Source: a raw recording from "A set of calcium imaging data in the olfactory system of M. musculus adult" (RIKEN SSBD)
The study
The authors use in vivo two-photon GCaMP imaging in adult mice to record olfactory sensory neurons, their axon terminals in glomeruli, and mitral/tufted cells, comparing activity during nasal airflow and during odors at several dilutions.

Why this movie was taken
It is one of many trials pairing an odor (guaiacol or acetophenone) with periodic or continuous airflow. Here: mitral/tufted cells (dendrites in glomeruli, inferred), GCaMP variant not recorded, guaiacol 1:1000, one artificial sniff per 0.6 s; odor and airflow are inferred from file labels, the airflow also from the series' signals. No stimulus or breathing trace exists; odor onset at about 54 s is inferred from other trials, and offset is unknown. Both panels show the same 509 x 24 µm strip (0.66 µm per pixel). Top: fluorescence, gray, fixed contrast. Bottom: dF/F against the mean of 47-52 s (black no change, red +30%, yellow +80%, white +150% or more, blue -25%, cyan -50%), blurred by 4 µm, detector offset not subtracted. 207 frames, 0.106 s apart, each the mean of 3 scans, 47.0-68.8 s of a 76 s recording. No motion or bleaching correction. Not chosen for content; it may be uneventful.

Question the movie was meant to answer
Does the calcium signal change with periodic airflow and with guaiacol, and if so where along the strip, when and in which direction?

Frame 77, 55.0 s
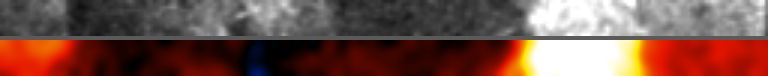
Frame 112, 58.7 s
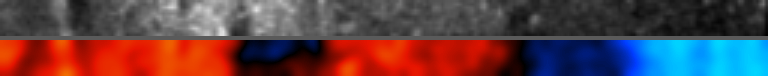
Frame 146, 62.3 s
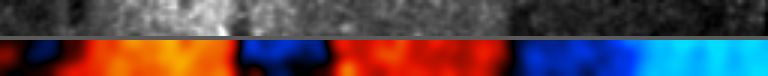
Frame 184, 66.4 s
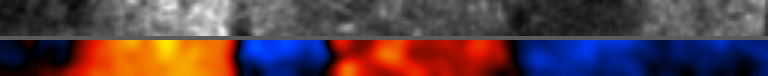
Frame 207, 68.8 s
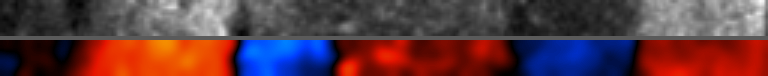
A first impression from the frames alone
Strongest airflow responder is silenced after one ordinary sniff of odor, then recovers sniff by sniff. Seen: the far end fires a normal airflow pulse at 55.0 s, misses the next, lies about 44% or more below its mean by 57-63 s with almost no pulse, and returns in graded steps from about 64 s to near its old swing at 68.8 s. Other territories keep pulsing, so airflow continued. Known: periglomerular, short-axon and granule cells can inhibit mitral/tufted cells, and some odorants suppress sensory neurons. Inference: the one-sniff delay, the absence of an odor burst in this trial and the ~3 s lag after probable odor offset suggest either strong lateral inhibition or guaiacol blocking the mechanosensitive/airflow response of one receptor type. The second would be an odor erasing the airflow channel, which the background does not explain.

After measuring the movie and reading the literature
Odor excites one glomerulus once, then silences it
In a mouse smelling guaiacol, one spot in the brain's first smell center that normally pulses with every puff of air gives one drawn-out response, goes silent for about eight seconds, and then regains its pulses sniff by sniff, while other spots in the same strip stay active.

What cannot be tested comes first. Only mitral/tufted signal from one strip is available, with one periodic guaiacol trial, no blank valve, no sensory-terminal imaging and no drugs. The event is seen; its cause is not.

The far-end glomerulus is the strongest airflow responder, with pulse amplitude 41.9 against 7-30 elsewhere. With guaiacol it gives one last event at 55.0 s and then none of the next 13 sniff cycles shows a normal pulse. Its amplitude is 1.0 or less from 57.5 to 63.5 s, and its mean falls below its old between-pulse trough. Four of the five other regions still pulse, so air moved. From 63.35 s pulses return in steps to full size. Tissue shifts are under 1 µm and the texture comes back. Averaging three scans could blur an onset by a frame, not make eight seconds of silence.

The last event is not quite ordinary. It fades slowly, with 0.60 left at 0.32 s against 0.33-0.37 for earlier pulses, but it is not taller, its half-width is normal, and its early arrival also occurs with acetophenone. Clearer evidence for excitation is movie 133: under continuous air, guaiacol drives the same glomerulus from about 30 to 121 and then holds it below baseline. Burst then silence thus appears in 2 of 2 guaiacol trials, and silence during odor in 0 of 3 acetophenone trials. A mechanical onset is unlikely, as airflow-responsive region C shows none, but is not excluded.

Why it stops is open. Silencing of its own sensory input by strong activation (about 45%) fits the slow fall, and the stepwise recovery resembles a longer form of that after acetophenone, where one sniff is missed in 2 of 2 periodic trials. Neighbor E also bursts and loses its airflow pulses. Against it, sensory neurons with OMP resisted such silencing, and region C loses three quarters of its airflow pulse without a fast burst, which suits inhibition inside the bulb (about 42%). That in turn must outlast E's activity and the odor by about 2.4 s. A pure receptor block, the reader's second idea, is weakened by the burst (about 10%).

Nearest opened paper: PMC7198493, burst-then-silence in knockout neurons. Odor suppression of mitral/tufted cells is established. What remains is one glomerulus whose airflow pulses vanish after a single event and return sniff by sniff, not found in the passages read. The likely source paper was not available, so it may already plot this.

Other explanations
(1) Feed-forward or lateral inhibition after the first volley, including presynaptic inhibition of sensory terminals, ~42%. FOR: signal falls below its no-pulse level; C's airflow pulses shrink by about three quarters at the same time; B, C, D stay raised after odor; early glomeruli suppress later mitral/tufted responses (PMC12236928). AGAINST: silence outlasts E's activity and the odor's inferred end (~61 s) by ~2.4 s; B stays high while F recovers, so B is a poor source; strong activation of B and D by acetophenone does not silence F. Unseen guaiacol-selective glomeruli cannot be excluded. (2) Guaiacol as inverse agonist or blocker of the receptor's airflow response, as the reader proposed, ~10%. AGAINST: the excitatory event in 133. FOR: that event could be mechanical, since no blank-valve movie exists and first pulses come early in all three periodic trials, which may reflect valve switching. Against a mechanical event: airflow-responsive C shows no fast onset in 133 (47, 45, 49, 57) and only a small modulation in 129. A mixed or late block is not excluded. (3) Movement, focus, bleaching or display artefact, <2%. (4) Airflow stopped: excluded by A-D.

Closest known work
Nearest opened: PMC7198493. Same: sensory neurons burst and then fall silent to repeated odor or mechanical puffs. Differs: OMP knockout, sensory-neuron recordings, normal neurons resist. What is left as new: one event then erased airflow pulses with stepwise recovery, in mitral/tufted signal of one glomerulus (1 periodic trial; burst-silence 2 of 2). PMC6597857 (opened): inhalation-linked odor suppression in 8 of 93 mitral and 5 of 240 superficial tufted responses under artificial inhalation, citing about a third of cells elsewhere; differs: single cells, no burst then loss of airflow pulses in passages read. PMC12236928 (opened): early glomeruli suppress later mitral/tufted responses for more than 180 ms; differs: far shorter. PMC4585128 (opened): 30 s odor reduces later responses for minutes through peripheral adaptation; differs: slower, partial. PMC13116878 (opened): cites airflow responses in ~50% of sensory glomeruli and mitral dendrites in 80%; nothing on odor erasing them in passages read. PMC7335155 (opened): antagonism between odorants in sensory neurons; differs: not odor against airflow. PMC3610170 (opened): general mitral/tufted dynamics. Inagaki et al. 2020 and Xu et al. 2020: known from citations only; PMC7443284 tried, not available.

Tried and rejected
Movement or focal loss. Duplicates, saturation, partial-region effects. Stopped airflow. Early arrival as a sign of guaiacol excitation: withdrawn, because acetophenone trials show it too. Unchanged half-width and peak height of the last event are kept as counter-evidence. Detrended swings vary before odor (10-52) because six frames per cycle and the linear detrending remove some pulses, so the swing test is supported by the sine fit. Frame-difference correlations of F with other regions in the silence (-0.56 to 0.61) ride on a tiny residual and are not used. Averaging and excerpting: each frame is the mean of 3 scans (0.106 s) and could blur order of onset or shape by one frame, but not create 8 s of silence; dF/F exaggerates or understates depth because the offset is not subtracted, so timing and relative pulse size are relied on; the excerpt ends at 68.8 s, so later behavior is unknown. One script failed on syntax, rerun. All ten searches used.

